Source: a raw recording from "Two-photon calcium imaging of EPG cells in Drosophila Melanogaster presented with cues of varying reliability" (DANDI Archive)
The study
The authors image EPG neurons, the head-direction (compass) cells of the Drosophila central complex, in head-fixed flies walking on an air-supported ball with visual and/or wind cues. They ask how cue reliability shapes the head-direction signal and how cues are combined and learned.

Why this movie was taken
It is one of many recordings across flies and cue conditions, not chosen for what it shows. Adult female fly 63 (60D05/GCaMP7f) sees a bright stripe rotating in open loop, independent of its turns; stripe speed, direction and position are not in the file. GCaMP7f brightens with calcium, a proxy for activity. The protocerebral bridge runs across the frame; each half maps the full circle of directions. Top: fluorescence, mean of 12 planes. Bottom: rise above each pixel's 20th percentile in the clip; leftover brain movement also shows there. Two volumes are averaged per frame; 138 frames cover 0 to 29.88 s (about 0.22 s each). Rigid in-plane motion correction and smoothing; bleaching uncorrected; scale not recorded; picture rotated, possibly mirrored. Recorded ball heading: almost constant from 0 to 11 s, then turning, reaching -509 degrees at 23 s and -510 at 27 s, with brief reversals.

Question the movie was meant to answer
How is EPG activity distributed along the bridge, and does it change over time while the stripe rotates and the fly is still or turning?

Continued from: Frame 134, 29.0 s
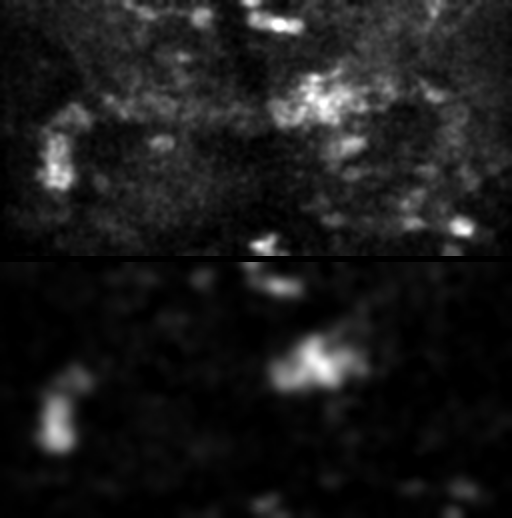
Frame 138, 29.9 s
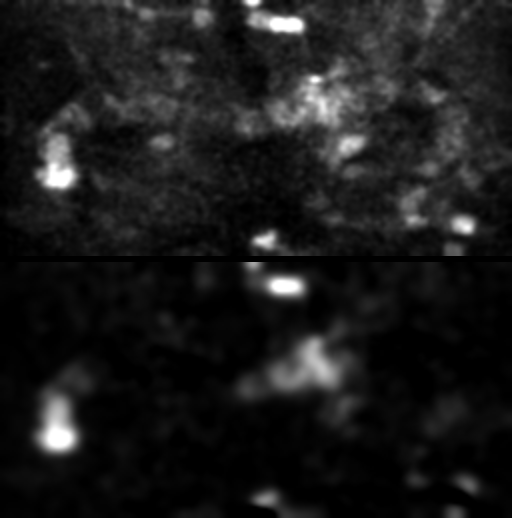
The EPG bump finishes its glide to the seam and begins to cross it just before the recording ends, about when I expected. In the first half, GCaMP7f activity shifts to the outermost end and strengthens until about 29.7 s. In the second half, the outer flank is lost by about 29.4 s and the remaining inner cluster slowly dims. By 29.7–29.9 s faint activity appears at the first half's inner end, with a weaker trace in the second half's outermost part, probably the leading edge of one bump straddling the seam.

This faint onset comes about 5.9 s after equally faint activity near 24.0 s, one usual cycle. The off-bridge structure near the midline brightens steadily again, strengthening the case for an EPG cell body.

Overall, the bump rotates repeatedly at the same pace through still periods and through turning in either direction, so the stripe is its most likely pacemaker, with behavioural state perhaps affecting how well activity persists; stripe position is needed to confirm this.

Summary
EPG neurons form a ring-shaped compass. From other work, recurrent excitation and shared inhibition maintain one activity bump, PEN turning signals shift it, and ring-neuron visual inputs anchor it. Here the bump appeared as paired patches, one per bridge half, usually moving together. With recorded heading almost constant, it faded by about 1.7 s, re-formed from 2.0 s, travelled along the arch, and was nearly gone by 6.8–7.4 s. It then repeated the cycle, with peaks near 3.7 and 9.6 s. As the fly began to move around 11 s, activity strengthened instead of fading; from 12.6 to 14.0 s, as sustained turning began, it shifted the opposite way, partly by crossfade. The rotation then resumed. In every cycle, still or turning, the bump stepped abruptly into the inner second half, near 4.3, 10.2, 15.9, 21.7 and 27.6 s. Near 18–20 and 24–26 s it crossed between the ends of each half without going silent, and another crossing was starting at 29.9 s. The stripe is the probable pacemaker, while movement or arousal perhaps sustained activity.

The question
The movie answers this partly. Distribution and change are clear: activity forms one bump represented twice, roughly one full half of the bridge apart, as at 0.0, 25.7 and 29.9 s, and it moves repeatedly in both behavioural periods. The steps are 5.7–5.9 s apart whether heading was constant (to 11 s), fell by 60–85 degrees per second (19–23 s), or swung back by about 57 degrees and forward again (23–27 s), so turning does not set the pace. In another open-loop recording of the same fly, the bump circled the opposite way in about 1.9 s although the fly again turned mainly in the same direction. The rotation is therefore not a fixed internal rhythm or a readout of turning, and visual drive is very likely. Stripe position is still needed to prove it, and turning's contribution to the 12.6–14 s reversal cannot be separated.

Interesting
1. The bump nearly vanished in both still-fly cycles but persisted at the same phase after 11 s, even when heading barely changed from 17 to 19 s. This could mean lasting arousal or, more speculatively, strengthened visual input. The same fly's other recording also began dim and brightened as turning began, and stayed bright through a later pause. The change is clear; its cause is uncertain. Test: align activity to stripe phase and total ball movement across flies, and silence candidate modulatory neurons.

2. Each cycle combines an abrupt step with slower glides. The same fly's other recording shows its largest phase jump in this half at the same place, between the middle and inner glomeruli, with the bump going the other way. This favours a fixed compass or arena position over turning. Ring-neuron inputs may anchor some headings more strongly, or the stripe may cross a poorly seen sector. The pattern is fairly certain, the mechanism a guess. Test: rotate the stripe at known constant speeds after shifting the offset between stripe and bump, and ask whether steps follow bridge position or stripe position.

3. The copies become unequal at one repeated position, then more equal. The first-half copy is then crossing glomeruli that are dim on every passage, and dim again in the same fly's other recording with opposite rotation. Uneven labelling or optical sampling among glomeruli is therefore likelier than a left-right imbalance tied to the stripe. Test: correct each glomerulus with a calcium-insensitive reference label, then compare stripe directions and darkness.

4. As turning began, the bump ran backward by nearly half the ring while heading changed by about 75 degrees. In a closed-loop recording of another fly, turns of this sign carried the bump in this backward direction, if both pictures share an orientation; PEN input may then have started the reversal and later opposed the stripe-led rotation. This is tentative. Test: turn-triggered bump velocity at matched stripe phases.

